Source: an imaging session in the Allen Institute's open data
# What VIP cells do between pictures depends on the picture

VIP interneurons in visual cortex are often treated as carriers of a general message: the animal is running, or something unexpected has happened. In this mouse they were more particular. Their activity rose in the grey gaps between flashes of a familiar picture, and how far depended on which picture it was. One picture let the cells in primary visual cortex climb higher with each repeat, while another held them near their resting level although the mouse was running. The difference persisted when a flash was left out. The cells were also more active before the picture changes that the mouse reported.

## The cells and the experiment

VIP cells, named for the vasoactive intestinal peptide they make, are inhibitory neurons concentrated in the upper cortical layers. Other work shows that they mainly inhibit somatostatin (SST) interneurons, which inhibit them in return. Because SST cells also inhibit excitatory neurons, a win for the VIP side can raise the sensitivity of the local circuit. Running boosts VIP cells mainly when stimuli are small or faint, whereas large or high-contrast stimuli favour SST cells (Dipoppa et al., 2018; Millman et al., 2020).

This Allen Institute session followed 161 VIP cells at once by two-photon calcium imaging, in one seven-month-old male. Of these, 83 lay in primary visual cortex (V1), at 75, 150 and 225 µm deep. The other 78 lay in the neighbouring lateral visual area (LM), at the same depths and at 300 µm. Activity is given as the percentage rise in fluorescence (ΔF/F) above its level when the mouse stood still late in the task. It was unevenly spread, with a tenth of the cells supplying about half of the signal.

For an hour, one of eight natural pictures flashed for 0.25 s every 0.75 s, and the mouse could earn water by licking when the picture changed. On 198 occasions a flash was omitted. Five minutes of grey screen came before and after the task, and a film came last. The mouse knew the pictures from 32 earlier sessions, but it performed poorly that day. It ran for two thirds of the hour and licked in time for only 40 of 314 changes, against 3 of 46 sham changes.

The cells showed the rhythm already known for familiar pictures (Garrett et al., 2020). In 148 of them, activity climbed during the grey gap and was cut down by the next flash. Their inferred firing peaked at flash onset and fell about sevenfold within 0.2 s. When a flash was omitted, 157 cells climbed further, taking the population to 54% ΔF/F instead of the usual 15%.

## Each picture sets its own level of VIP activity

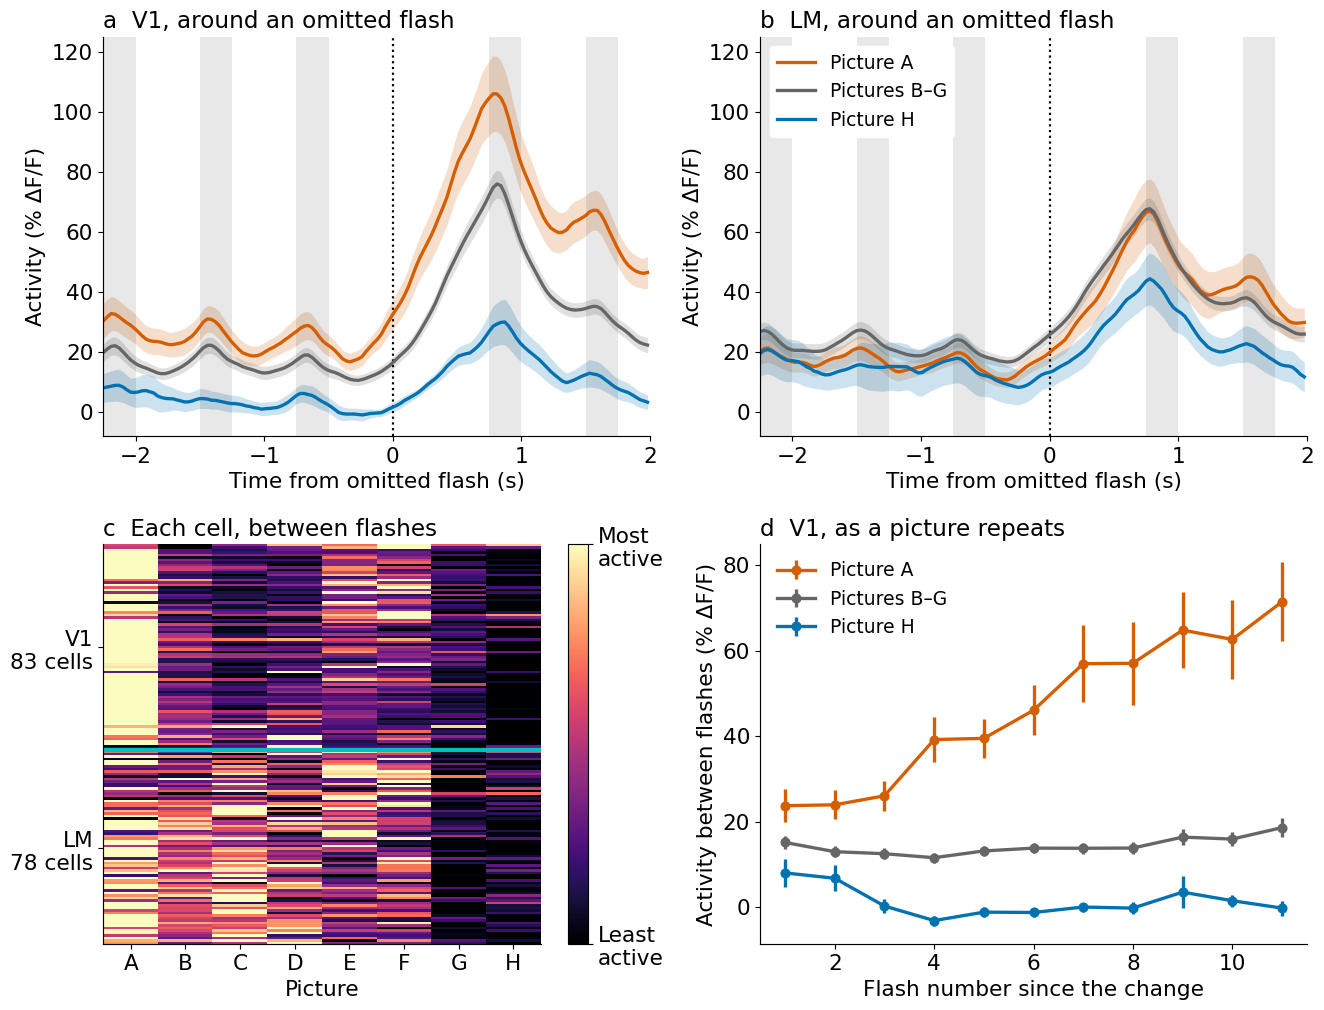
*Activity while the mouse ran. Pictures are lettered from most to least VIP activity. Grey bars mark flashes; bands and error bars are standard errors. The 16 omissions of A followed weaker activity than was usual for that picture.*

At the end of the gap, V1 cells reached 54% ΔF/F with picture A, between 8% and 19% with pictures B to G, and about zero with picture H. The picture mattered significantly for 114 of the 161 cells. They largely agreed with one another: 66 of the 83 V1 cells were most active with A, and 130 cells across both areas were least active with G or H. LM had no clear favourite. Pictures A and C each brought it to 30% ΔF/F, against 6% for G and H.

The cells also differed enough to form a pattern for each picture. From a single grey gap, their combined activity identified the picture 81% of the time in held-out stretches of the session, where chance is 12.5%. Their average alone managed 25%. Much of this information lay in small, sustained differences lasting seconds, without which accuracy was 44%.

The pictures also changed how the mouse ran. It ran steadily through A to D but stopped and started during E to H. A typical moment of running came 6 to 12 s into a run for the first four, and only 2 to 3 s in for the others. Because VIP activity grows during a run, this blurs the order of the middle pictures, but it does not explain the extremes. Between 1 and 5 s into a run, V1 cells still reached 51% ΔF/F with A, 7% to 16% with B to G, and 1% with H. Recent running, licking, pupil size and eye position together identified the picture only 23% of the time. Picture A was equally effective in both halves of the hour, and it was the favourite of 45 of the 60 V1 cells that stood out most clearly from the background glow.

One possible mechanism is that each picture recruits a different amount of inhibition. A patch of V1 sees only a small part of the screen. If picture A has little contrast there, it would drive SST cells weakly and let the VIP cells recover early. LM pools over more of the screen, which could even out the differences. This is a guess, since neither SST cells nor the pictures' content were measured, and A might instead supply delayed excitation.

## Repetition builds up activity for one picture

Sensory responses usually shrink with repetition, but with picture A the V1 cells grew more active. During unbroken running they rose from 22% ΔF/F over the first three flashes to 67% over flashes eight to twelve, growing in 18 of 20 sequences (p < 0.001) while the mouse slowed slightly. The other seven pictures together took V1 only from 16% to 22%, about what a lengthening run brings anyway. In LM the growth with A was smaller and uncertain, from 21% to 31% (p = 0.06).

A general anticipation of the next change should apply to every picture, so this build-up looks like an effect of A itself, strongest in V1. Mutual inhibition could produce it: once VIP cells gain a little ground, they weaken the SST cells that restrain them and gain more on the next flash. Fading of the picture's inhibitory effect would do the same. Slow accumulation of calcium may exaggerate the growth.

## The response to a missing flash depends on the picture before it

While the mouse ran, an omission drove V1 cells to 104% ΔF/F after picture A and to 29% after H. Much of A's lead over the middle pictures was already there when the omission began. The new rise was 66 percentage points after A and 41 to 65 after B to G, but only 24 after H. LM ranged less widely, reaching 38% to 76% ΔF/F, and its rise did not differ reliably between pictures.

About a second after the last picture had left the screen, the population still identified it in 42% of omissions, whereas shuffled labels never exceeded 18%. Leftover fluorescence explains only part of this, because the new rise during the omission identified the picture 28% of the time on its own.

This differs from a published account of the same task, which describes the VIP omission response as a non-specific surprise signal with no information about the preceding picture (Najafi et al., 2025). The many cells recorded together here, or an unusually selective patch of V1, may account for the difference.

The result need not mean that the cells predict a particular picture. They may simply be recovering from inhibition whose depth the last picture set. Two observations fit that simpler reading. First, the omission response depended heavily on the animal's state, reaching 68% ΔF/F during running and 13% during stillness. Second, when the flashes stopped for good, activity during running averaged 73% ΔF/F over five minutes of grey screen, compared with 9% over the last five minutes of the task. A level that can be held for minutes without any surprise suggests that the flashes had been holding the cells down, and that an omission briefly lets them go.

## Running recruits the cells over seconds, and sprints barely do

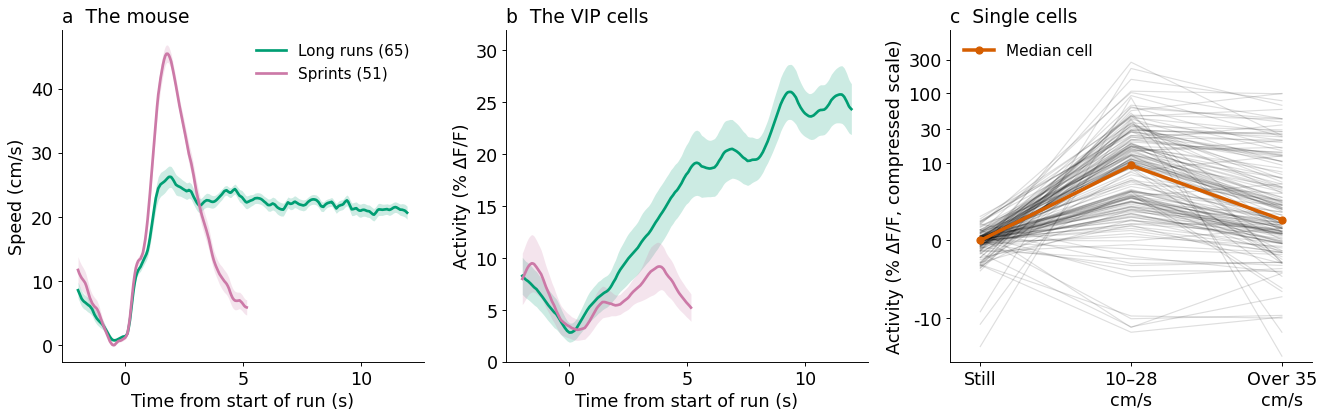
*Long runs lasted over 12 s. Sprints lasted under 6 s and exceeded 35 cm/s. Each grey line on the right is one cell.*

As expected, running raised activity during the task, from 1% to 19% ΔF/F. The rise was significant in 100 cells, and one cell fell. The surprise was how slowly it came. In 65 long runs the mouse reached full speed within about 2 s, but the cells kept climbing, from 10% ΔF/F at around 2.5 s to 25% at around 10 s. Over that interval speed dropped from 24 to 21 cm/s and pupil diameter changed by less than 1%. Activity rose in 136 cells, significantly in about half of them, and inferred firing doubled, which argues against a merely sluggish indicator. Long runs tended to begin during pictures E to H and continue into A to D, but about three quarters of the climb remained after allowing for the pictures.

Later in the session the mouse often sprinted, reaching about 45 cm/s and stopping within seconds. These 51 sprints raised the cells to only 7% ΔF/F, about the same as the opening seconds of long runs during that part of the session. Accordingly, 117 cells were significantly less active above 35 cm/s than at 10 to 28 cm/s. About half of this gap arose because fast running came early in a run, late in the session and with less favourable pictures. The rest may be a true preference for moderate speed.

A slow climb also appeared in the few longer runs on the final grey screen, with no pictures to cause it. On grey, running excited 98 cells and suppressed 14, a few of which it had excited during the task.

Acetylcholine is known to excite VIP cells, and a modulator that accumulates during a run would give this time course. A slow shift in the balance with SST cells would too. Sprints might also be a different behavioural state from steady running.

## The cells were more active before changes that the mouse answered

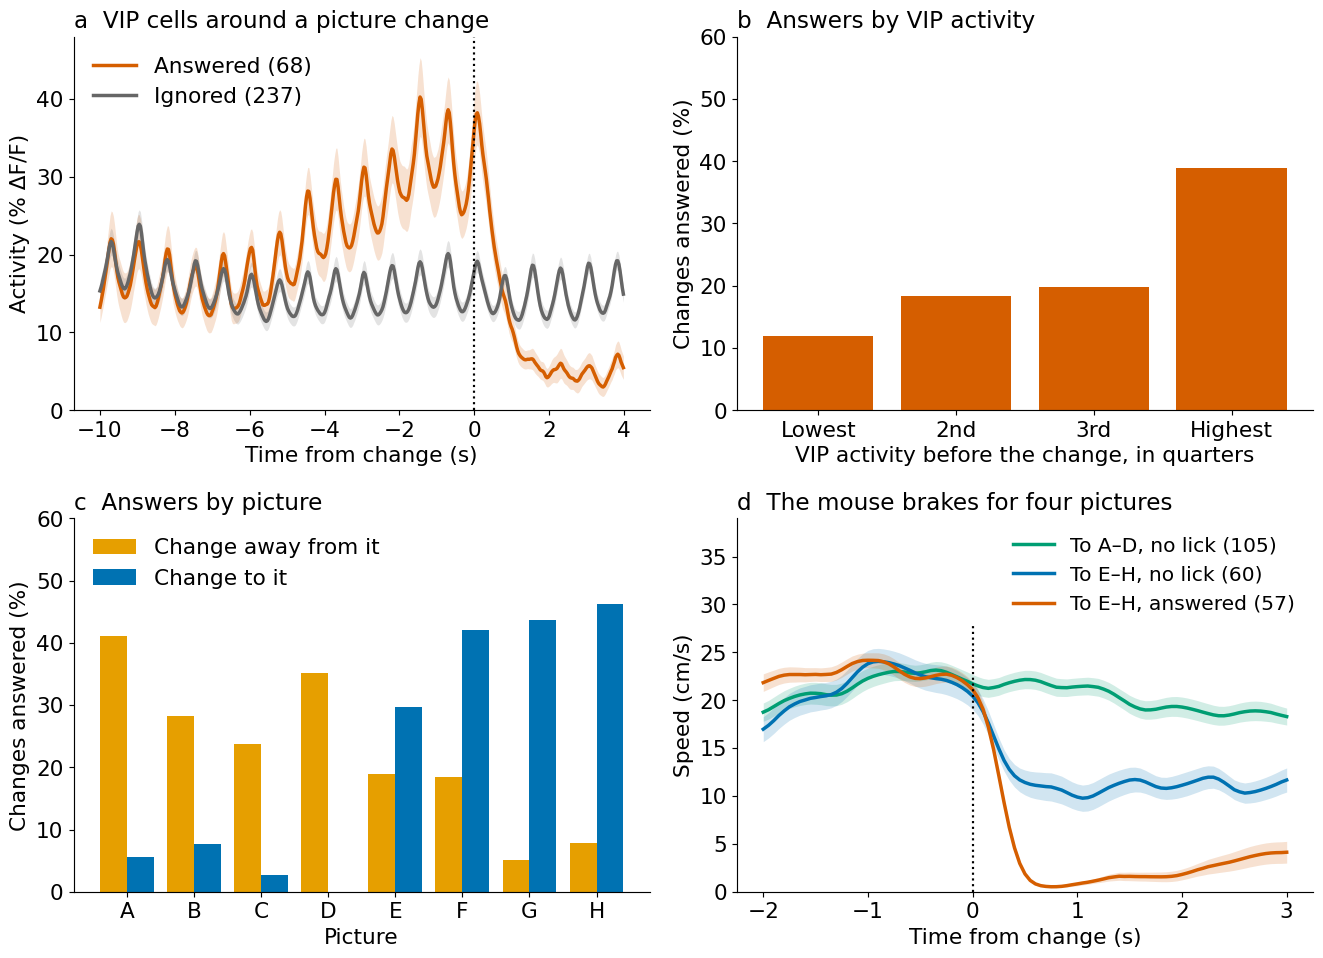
*Answered changes drew a lick within about a second, including 28 licks slightly too late for reward. Ignored changes drew none for at least 3 s. The last panel shows changes that came during running.*

In the 1.5 s before a change, VIP activity averaged 31% ΔF/F if the mouse went on to answer and 14% if it did not. The mouse answered 39% of changes when activity was in its top quarter and 12% when it was in its bottom quarter. The difference emerged only in the last five or six seconds, which argues against long spells of engagement. It held for rewarded answers alone, during running alone, and without picture A. Activity was not unusually high before stray licks at unchanged pictures, so it was probably not just an urge to lick.

The pictures themselves mattered more. The mouse answered 41% of changes that brought in one of E to H, but only 4% of those that brought in one of A to D. Even when it did not lick, it halved its running speed on 55% of arrivals of E to H, against 10% for the others, so many ignored changes were evidently seen. VIP levels match this split only at the extremes. The mouse answered 41% of changes away from A and 6% of changes to it, and the pattern reversed for G and H (6% and 45%). Yet E and F, which at the same stage of a run gave as much activity as B to D, were answered on arrival about ten times as often.

VIP activity still predicted the answer after allowing for both pictures, the speed and length of the run, pupil size and recent behaviour (p = 0.01). It added little, however, lifting a held-out prediction score from 0.84 to 0.85, where 0.5 is chance and 1 is perfect.

Stimulating VIP cells improves the detection of contrast increases in other experiments (Cone et al., 2019), so a disinhibited cortex may have answered the new picture more strongly. Alternatively, this poorly performing mouse may have been reacting to particular pictures, with VIP cells reflecting the picture and the run without affecting the choice.

After a reward, activity collapsed from 28% to 4% ΔF/F, falling significantly in 136 cells. Reward excites most VIP cells in mice learning an auditory task (Szadai et al., 2022). Here the mouse stopped running to drink, and 36 of its 40 earned rewards came with a switch to one of E to H. Unrewarded answers brought a similar fall, so stopping and the new picture probably dominated.

## Deep cells rise sooner and are less suppressed by a film

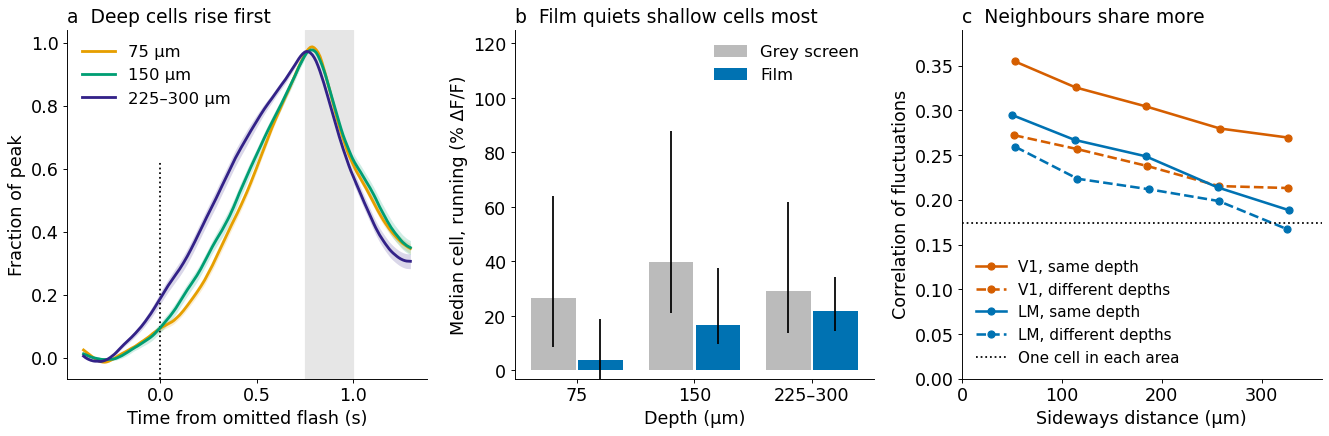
*Left, the rise during an omission. Middle, the final grey screen compared with the film; lines span the middle half of the cells. Right, correlations that remain after allowing for pictures and behaviour.*

Among 122 cells with a large omission response, those at 75 µm reached half their peak 0.43 s after the missing flash was due. Those at 150 µm took 0.38 s, and those at 225 to 300 µm took about 0.31 s. Deeper cells were earlier in both areas, although in LM the two middle depths were out of order. Scanning delays cannot be the cause, because V1 cells at 150 and 225 µm were imaged at the same instant and still differed by more than 0.1 s.

The film separated the depths more sharply. During running on grey, the median cell was about equally active at the shallowest and deepest levels, at 27% and 29% ΔF/F. The film cut the shallow figure to 4% but the deep one only to 22%. Just 2 of the 71 shallowest cells were more active during the film, compared with 13 of the 44 deepest. This gradient also held in each area separately, though the film was shown in a single block at the end.

Deeper VIP cells may receive more visual excitation to offset their inhibition, or less inhibition to begin with. They may also be different cells, since molecular subtypes of interneuron differ in how they follow brain state (Bugeon et al., 2022). Either way, the film shifted the balance of VIP activity away from the cells nearest the surface.

## The cells fluctuate together, most strongly with their neighbours

After allowing for picture, repetition, running, pupil size and slow drift, 97% of cell pairs still tended to rise and fall together from flash to flash. The correlation averaged 0.25 within an area and 0.18 between V1 and LM. One common fluctuation accounted for 31% of the remaining variation in V1 and 27% in LM. The next largest accounted for only 5% to 6%, so there was little sign of separate, competing groups.

Within an area, correlation fell from 0.29 for cells less than 75 µm apart sideways to 0.20 for cells more than 300 µm apart. The decline was similar for pairs at different depths, which makes stray light between neighbours an unlikely cause. In V1, depth mattered more than sideways distance. Correlation was 0.32 at the same depth and 0.19 across 150 µm of depth. A shallow V1 cell was therefore no more closely tied to the deep cells beneath it than to shallow cells in LM (0.20). The depth effect in LM was weaker, from 0.26 to 0.20.

Sideways movement of the image explained almost none of this. A few closely spaced pairs may each be one cell seen twice, and they do not contribute to the distance and within-area figures. The pattern suggests a broad input common to both areas, perhaps modulatory or tied to movements that went unmeasured, combined with local inputs that vary with position and depth.

## What this suggests about the circuit

In this one mouse, VIP activity reflected at least two things: a drive that grew over seconds of running, and an apparent suppression that depended on the picture and on the cell's depth. The gaps between flashes revealed the balance between them. If these cells disinhibit their neighbours as they do in other experiments, each picture leaves the cortex with a different sensitivity to whatever comes next. Recording SST and excitatory cells while varying the local contrast of the pictures would test that idea directly.

